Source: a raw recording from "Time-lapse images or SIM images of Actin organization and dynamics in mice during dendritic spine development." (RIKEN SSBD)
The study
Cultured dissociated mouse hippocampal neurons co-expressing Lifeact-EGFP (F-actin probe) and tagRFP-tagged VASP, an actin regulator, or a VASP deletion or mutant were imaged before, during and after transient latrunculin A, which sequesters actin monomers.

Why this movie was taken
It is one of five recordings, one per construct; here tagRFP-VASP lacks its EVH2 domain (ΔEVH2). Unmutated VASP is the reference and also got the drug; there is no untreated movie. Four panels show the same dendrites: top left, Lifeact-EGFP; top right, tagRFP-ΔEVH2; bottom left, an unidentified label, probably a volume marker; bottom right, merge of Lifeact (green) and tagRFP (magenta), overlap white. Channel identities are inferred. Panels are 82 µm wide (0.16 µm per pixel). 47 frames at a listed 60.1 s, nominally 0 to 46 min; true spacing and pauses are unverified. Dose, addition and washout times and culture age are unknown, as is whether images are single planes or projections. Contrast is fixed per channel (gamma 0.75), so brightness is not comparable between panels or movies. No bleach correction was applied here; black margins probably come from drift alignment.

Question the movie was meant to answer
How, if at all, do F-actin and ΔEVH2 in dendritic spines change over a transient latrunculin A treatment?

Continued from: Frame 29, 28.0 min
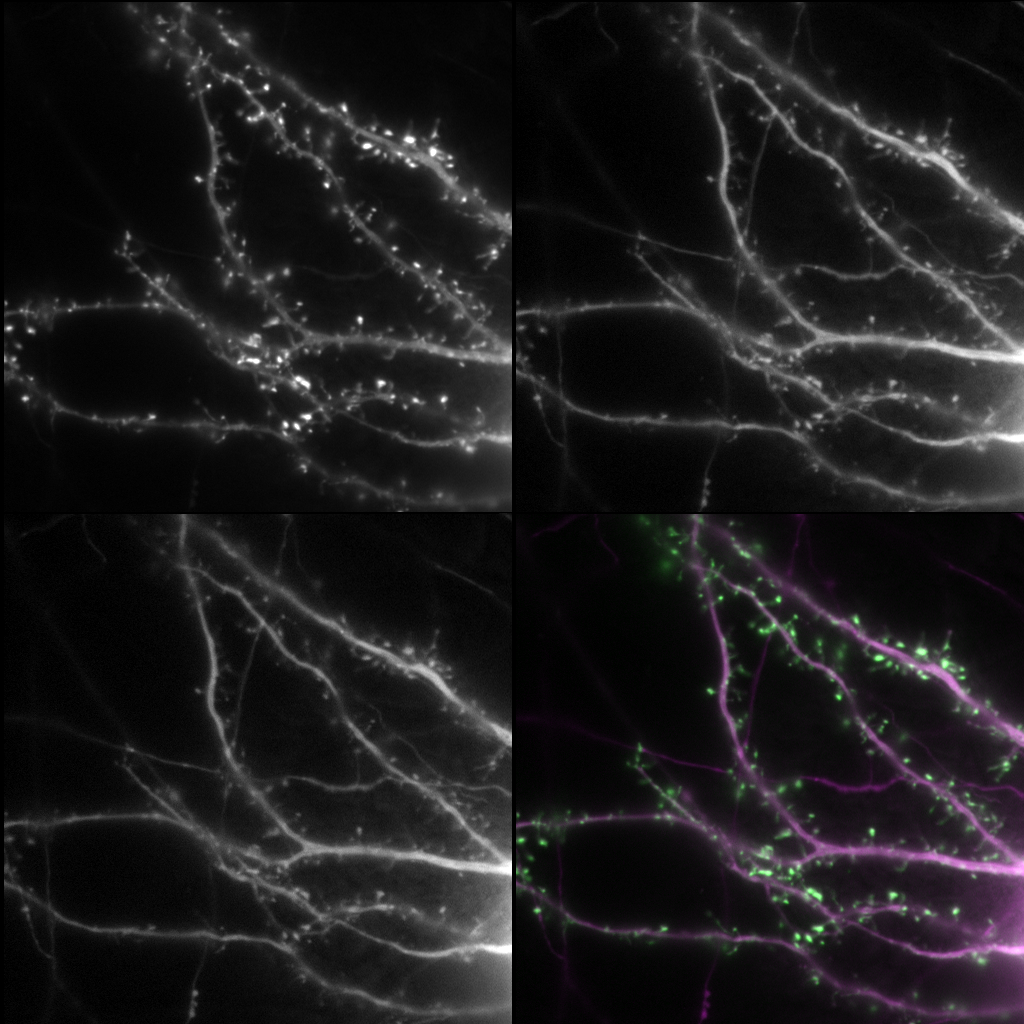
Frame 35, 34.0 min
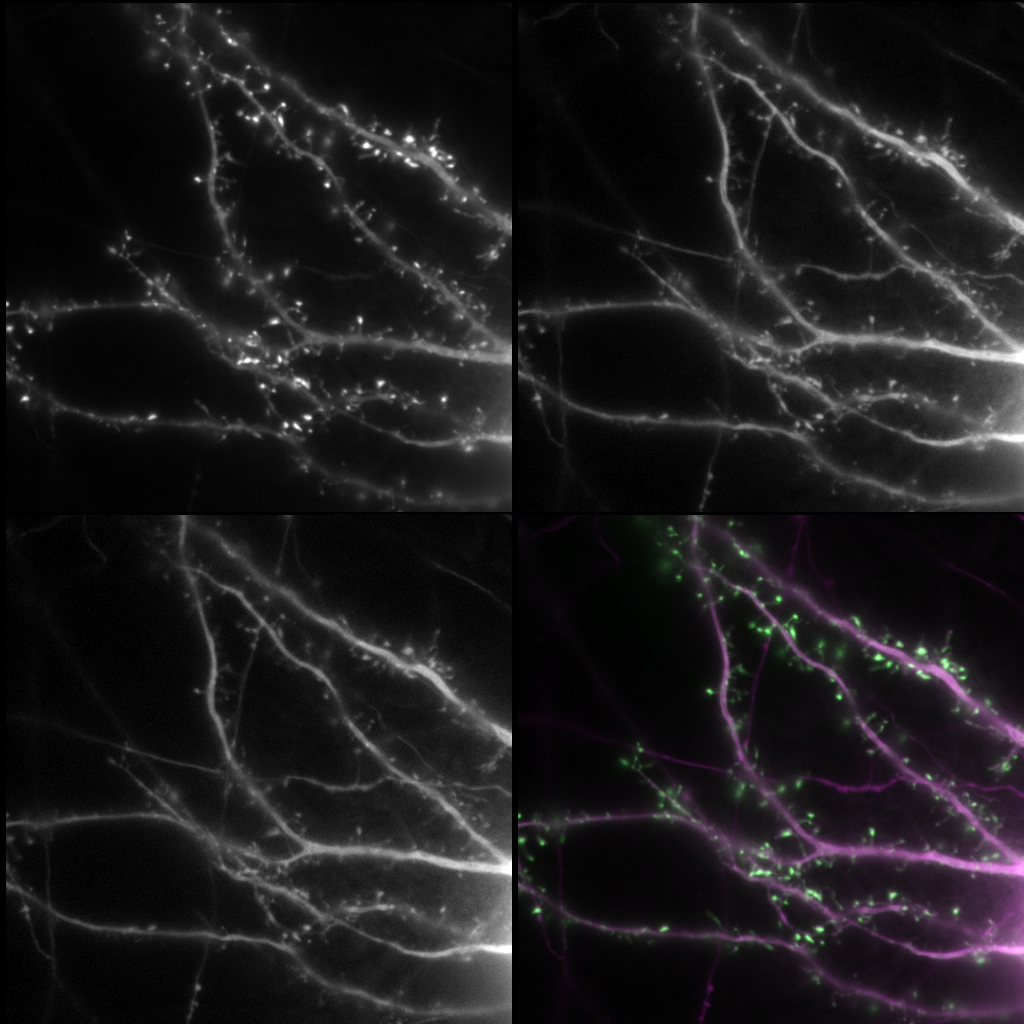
The spines remain F-actin-rich through 34 min, but their F-actin resumes a slow decline. Lifeact in the heads falls by roughly a tenth from 28 min while the shafts barely change, and the probable volume marker in the heads also holds. Bleaching alone should dim heads and shafts together, so disassembly probably still slightly outpaces growth as the recovery relaxes.

Individual actin networks keep remodelling. At the tip of the short dendrite beside the middle branches, already forked since regrowth began, the outermost Lifeact-rich head moves outward by about 0.5 µm between 30 and 33 min and grows brighter. ΔEVH2 and the probable volume marker move with it, so membrane and cytoplasm advanced with the actin, probably through local barbed-end growth. A swaying spine could look similar.

In the crowded junction, the broad, partly ring-like Lifeact shape dims and breaks into smaller foci while its volume signal stays, which suggests loss of actin from a persisting structure. The bar-like pair of heads beside it persists and brightens.

ΔEVH2 still follows the volume marker without accumulating in heads. The beaded row on the probable axon now shows fewer distinct beads in both channels, again favouring moving contents.

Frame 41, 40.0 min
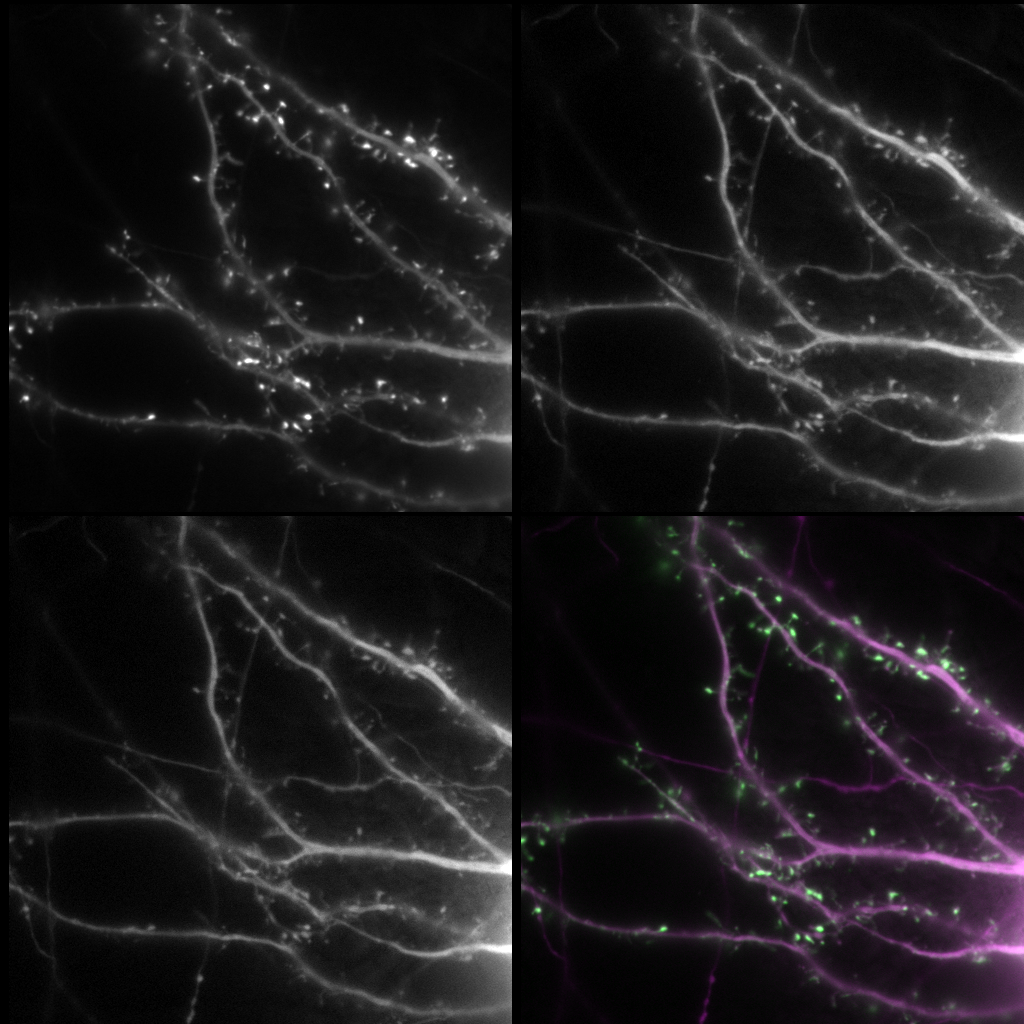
The spines keep F-actin-rich heads through 40 min, but the slow decline continues. Lifeact in the brightest heads falls by another tenth or so since 34 min, while the shafts and the probable volume marker in the heads barely change. The heads therefore keep their size as their F-actin thins, more as expected from a relaxing overshoot than from bleaching or a returning block, which would push Lifeact back into the shafts. Many bright heads persist in place, including the isolated one beside the middle dendrite, so continuing filament turnover is compatible with stable spine positions.

Remodelling is local. Beneath the thick upper dendrite, a thin arc joins two neighbouring heads at about 37 to 38 min and closes them into a small loop. ΔEVH2 and the probable volume marker outline it too, so the membrane itself is curved, perhaps through uneven actin growth; two touching spines could look similar. On the other side of the middle dendrite, the far limb of an angled protrusion fluctuates in Lifeact without clearly lengthening. The outer head at the tip of the short dendrite holds its new position, so its outgrowth has stalled.

ΔEVH2 still follows the probable volume marker, so more than 20 minutes of restored F-actin have not visibly enriched it in heads. The beaded row on the lower probable axon rearranges again in both channels, consistent with moving contents.

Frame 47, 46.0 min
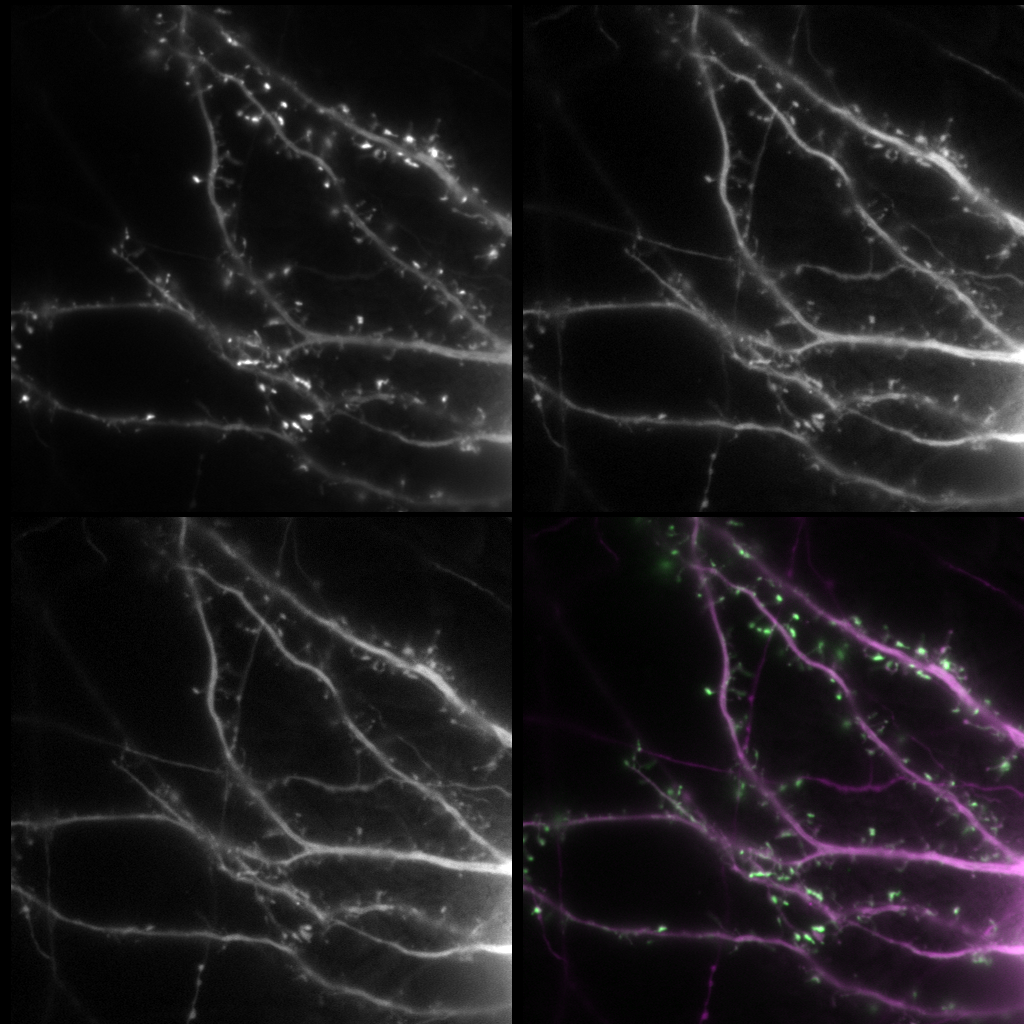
The spines end the recording still F-actin-rich, about 30 nominal minutes after regrowth began, so the drug's effect on Lifeact distribution was largely reversible. Lifeact in the brightest heads declines a little further and ends close to its level at 0 min, still above the shafts, and the isolated head beside the middle dendrite stays bright.

Individual spines keep remodelling. The small loop beneath the thick upper dendrite persists and becomes more closed, still outlined by ΔEVH2 and the probable volume marker. The far limb of the angled protrusion beside the middle dendrite loses about half of its Lifeact but less of its volume signal, so its actin thins more than the process itself withdraws. In the lower cluster, a compact head extends sideways from about 41 min above a fan-shaped protrusion that also fills with ΔEVH2 and the probable volume marker, so ΔEVH2 again changes with volume.

Across loss and regrowth of F-actin, ΔEVH2 never clearly concentrated in spines as Lifeact did, supporting a mainly soluble pool. In the full-length VASP recording, the tagRFP signal in heads rises by about 40% over the volume marker around recovery, and by about 25% without EVH1, against less than 10% here. EVH1 and the proline-rich region therefore seem insufficient for strong spine retention, and EVH2 is the likely requirement, although each construct is represented by one recording.

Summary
Dendritic spines keep F-actin-rich heads by continually replacing subunits lost from filaments, so sequestering monomers should let the network run down. At 0 min Lifeact was concentrated in heads, while ΔEVH2 filled the shafts like the probable volume marker. Between 3 and 4 min Lifeact left the heads and spread through the shafts, probably as latrunculin took effect. This low-F-actin state held through 13 min, although many spines persisted as thin or stubby protrusions. From 14 to 16 min Lifeact returned to heads, including some that had visibly persisted, probably after washout freed monomers. At about 17 min the brightest heads held roughly half as much Lifeact again as at the start. They then declined slowly, with a pause at about 22 to 28 min, and ended near their starting level at 46 min, while shaft Lifeact and head volume changed little and individual spines remodelled. ΔEVH2 kept its volume-like distribution throughout; its small changes in heads were mostly shared by the probable volume marker.

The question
Spine F-actin, reported by Lifeact, falls sharply and then recovers: compare 0, 10 and 16 min, with heads still Lifeact-rich at 34 and 46 min. ΔEVH2 shows no strong matching loss or return. It stays mainly in shafts, and its rise in heads at 16 min is mostly shared by the probable volume marker, leaving an excess of less than 10%. The same comparison gives about 40% for full-length VASP and 25% for ΔEVH1 around recovery, and in both of those recordings the rise begins before most Lifeact returns to the heads. Losing EVH2 is therefore the likely reason that ΔEVH2 fails to accumulate, though each construct has one recording. The movie answers the F-actin part clearly in direction, but not in exact kinetics, because drug times and frame spacing are unverified. For ΔEVH2, strong enrichment with F-actin is unlikely; weak binding, or slight leakage of Lifeact signal into the tagRFP channel, could explain the small excess.

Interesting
1. Many spines outlast most of their F-actin by about 10 nominal minutes, and many refill in place: almost two-thirds of the starting heads have an F-actin head within 0.5 µm at 17 and 22 min, against under a tenth by chance. Adhesions, the postsynaptic scaffold or residual filaments could preserve them. Persistence is fairly certain; the cause is not. Image PSD-95 with a membrane marker, then repeat after disrupting adhesion.

2. F-actin overshoots on recovery, peaking at about 17 min and relaxing over the following half hour, while heads keep their regained volume. Released monomers or altered signalling might briefly favour polymerization. Confidence is moderate: bleaching and focus could contribute, but shaft Lifeact and the volume marker stay nearly steady. Volume-normalized z-stacks, vehicle controls and actin FRAP during recovery would test it.

3. Some late spines look curved or looped, notably beneath the thick upper dendrite, where a thin arc joins two neighbouring heads at about 37 to 38 min and the loop remains at 46 min in all three channels. Uneven growth might make cup-shaped heads, or the spines might be wrapping a presynaptic partner. Confidence is low, because touching spines could look similar. Three-dimensional super-resolution imaging with membrane and presynaptic labels, compared with untreated neurons, would distinguish these.

